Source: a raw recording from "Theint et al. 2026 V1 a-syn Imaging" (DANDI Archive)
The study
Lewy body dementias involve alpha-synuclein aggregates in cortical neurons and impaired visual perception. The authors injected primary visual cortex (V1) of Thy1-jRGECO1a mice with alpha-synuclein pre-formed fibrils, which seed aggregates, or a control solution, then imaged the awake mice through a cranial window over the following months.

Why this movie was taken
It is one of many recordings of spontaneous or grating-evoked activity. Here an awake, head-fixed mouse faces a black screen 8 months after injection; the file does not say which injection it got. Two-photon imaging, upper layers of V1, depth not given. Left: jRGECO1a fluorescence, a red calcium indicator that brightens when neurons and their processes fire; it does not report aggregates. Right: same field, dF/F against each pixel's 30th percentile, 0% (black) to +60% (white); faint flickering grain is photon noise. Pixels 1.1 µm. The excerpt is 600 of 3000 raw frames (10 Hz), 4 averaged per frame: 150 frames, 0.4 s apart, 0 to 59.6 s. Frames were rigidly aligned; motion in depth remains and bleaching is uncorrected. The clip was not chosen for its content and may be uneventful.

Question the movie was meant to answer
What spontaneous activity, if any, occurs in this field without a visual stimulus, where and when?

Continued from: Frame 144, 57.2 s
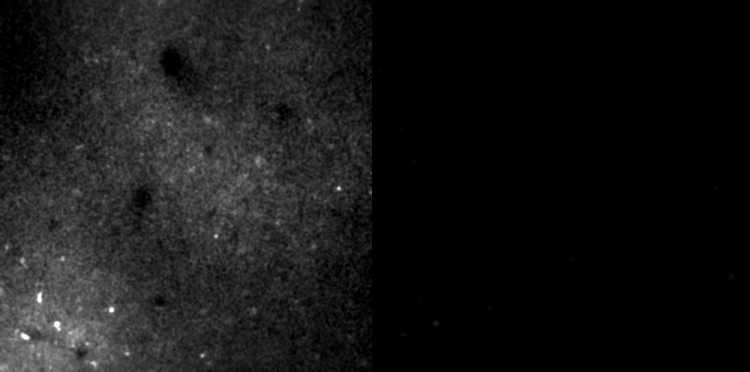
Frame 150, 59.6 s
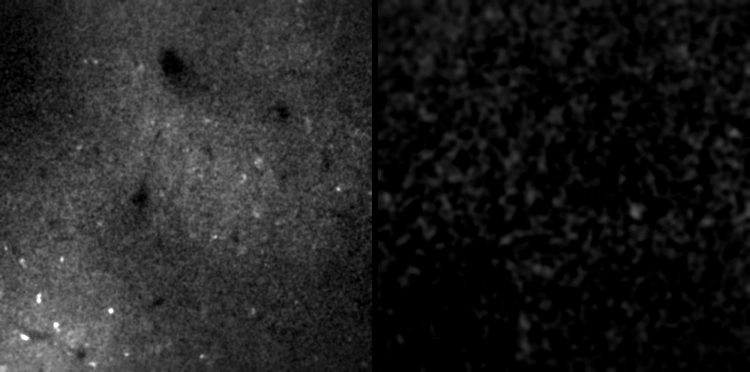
The neuropil's shared signal stays almost absent through 57.6 s, its lowest point at about 15% below average, then returns from right to left. It is first faint at the lower right at 58.0 s, covers the centre and right by 58.4 s and nearly the whole field by 59.2 s. By 59.6 s it is draining, most completely from the lower half. Renewed, then waning, input to many dendrites and axons could do this. Vessel shape does not track the signal and the fine pattern of the field is not replaced, so depth motion is not the obvious cause, though a small tilt could still shape the sideways spread.

Local activity stays weak. A site near the centre that was active at 18.8 to 19.2 s brightens at 58.4 and 58.8 s. Two compact sites, one beside the lower vessel and one below the large vessel, stand out only at 59.2 s, and the right-hand site that fired repeatedly in the first 21 s returns at 59.6 s. These are probably brief transients in small cells or dendrites.

Over the minute, this field shows sparse, brief, scattered local activity, in which a small set of sites fires again and again. The shared fluctuation is probably neuropil firing for much of the clip, least certainly while the tissue was displaced.

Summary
Excitatory neurons in upper V1 send dendrites and axons through a dense neuropil. When they fire, calcium enters and brightens jRGECO1a, then is cleared within a few tenths of a second. Over this minute, local activity was sparse, with small somata and probably dendrites lighting briefly, often the same ones again. A soma right of centre was active at 0.0, 10.4, 14.8, 31.6 to 32.0, 34.0, 43.6 and 49.2 to 50.0 s. A ring-shaped cell fired at 22.0 s together with a soft structure among the corner puncta, which faded smoothly until 23.6 s. The strongest bursts came near the smaller central vessel at 38.0 s and right of centre at 41.6 s, the latter decaying stepwise to 42.8 s. The neuropil's shared signal rose and fell repeatedly, highest near 22.4 and 24.8 s and lowest at 5.6, 48.4 and 57.2 to 58.0 s. The brain moved in depth at 22.4 to 22.8 s, partly settled by about 28 s, and shifted again from 36.0 to 38.8 s.

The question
Largely answered for local activity. Spontaneous activity occurs as brief local transients scattered across the field, with no evident spatial order, in a small set of sites that reactivate. The best evidence is the site rising from 40.8 s and decaying from 41.6 to 42.8 s, the soma right of centre and the corner cell that stayed active at 49.2 to 50.0 s while the neuropil collapsed, and the 22.0 s ring. The main ringed cells are faintly outlined in averages of other periods, so they were already in the imaged plane. The shared fluctuation is probably neuropil firing for much of the clip: vessel shape did not follow it, fixed puncta did not dim with it, there was no net bleaching, and a recording of the same mouse with no detected sideways shift fluctuates by a similar amount. This is least secure at 22.4 to 27 and 36 to 39 s, when depth changed, and small shifts remain possible elsewhere. Nothing here shows aggregates or which injection was given.

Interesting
1. A few sites reactivate. The soma right of centre fired at least seven times, and several sites repeated within the first 22 s, when the plane was stable: one on the right at 10.0, 12.8 to 14.0, 18.0 and 20.4 s, another near the right edge at 8.8, 13.2, 17.2 and 21.6 s. A few cells may receive recurring input. Confidence is moderate; some others, such as the upper-right spot of 24.4 and 38.4 s, follow the displaced plane and may be focus. Test by tracking these sites through all 3000 frames with a calcium-independent reference fluorophore.

2. The two highest neuropil peaks, at 22.4 and 24.8 s, bracket the move in depth and a sideways jolt at 24.4 s. Movement or arousal may recruit shared input, or the displacement may have brightened the field. Confidence is low, from one episode. Test with pupil and body tracking, fast volumetric imaging and the same reference fluorophore.

3. The brightest corner puncta show no dF/F beyond that of the neuropil around them. They may be lipofuscin or lysosomal indicator, since jRGECO1a accumulates in LAMP-1-positive lysosomes of mouse V1 neurons (PMC4846379). Confidence is high that they do not follow firing, although their steadiness in the raw image is not the reason because the brightest are at the display's limit; it is moderate to low about identity. Test with emission spectra, LAMP1 staining and indicator-free littermates.

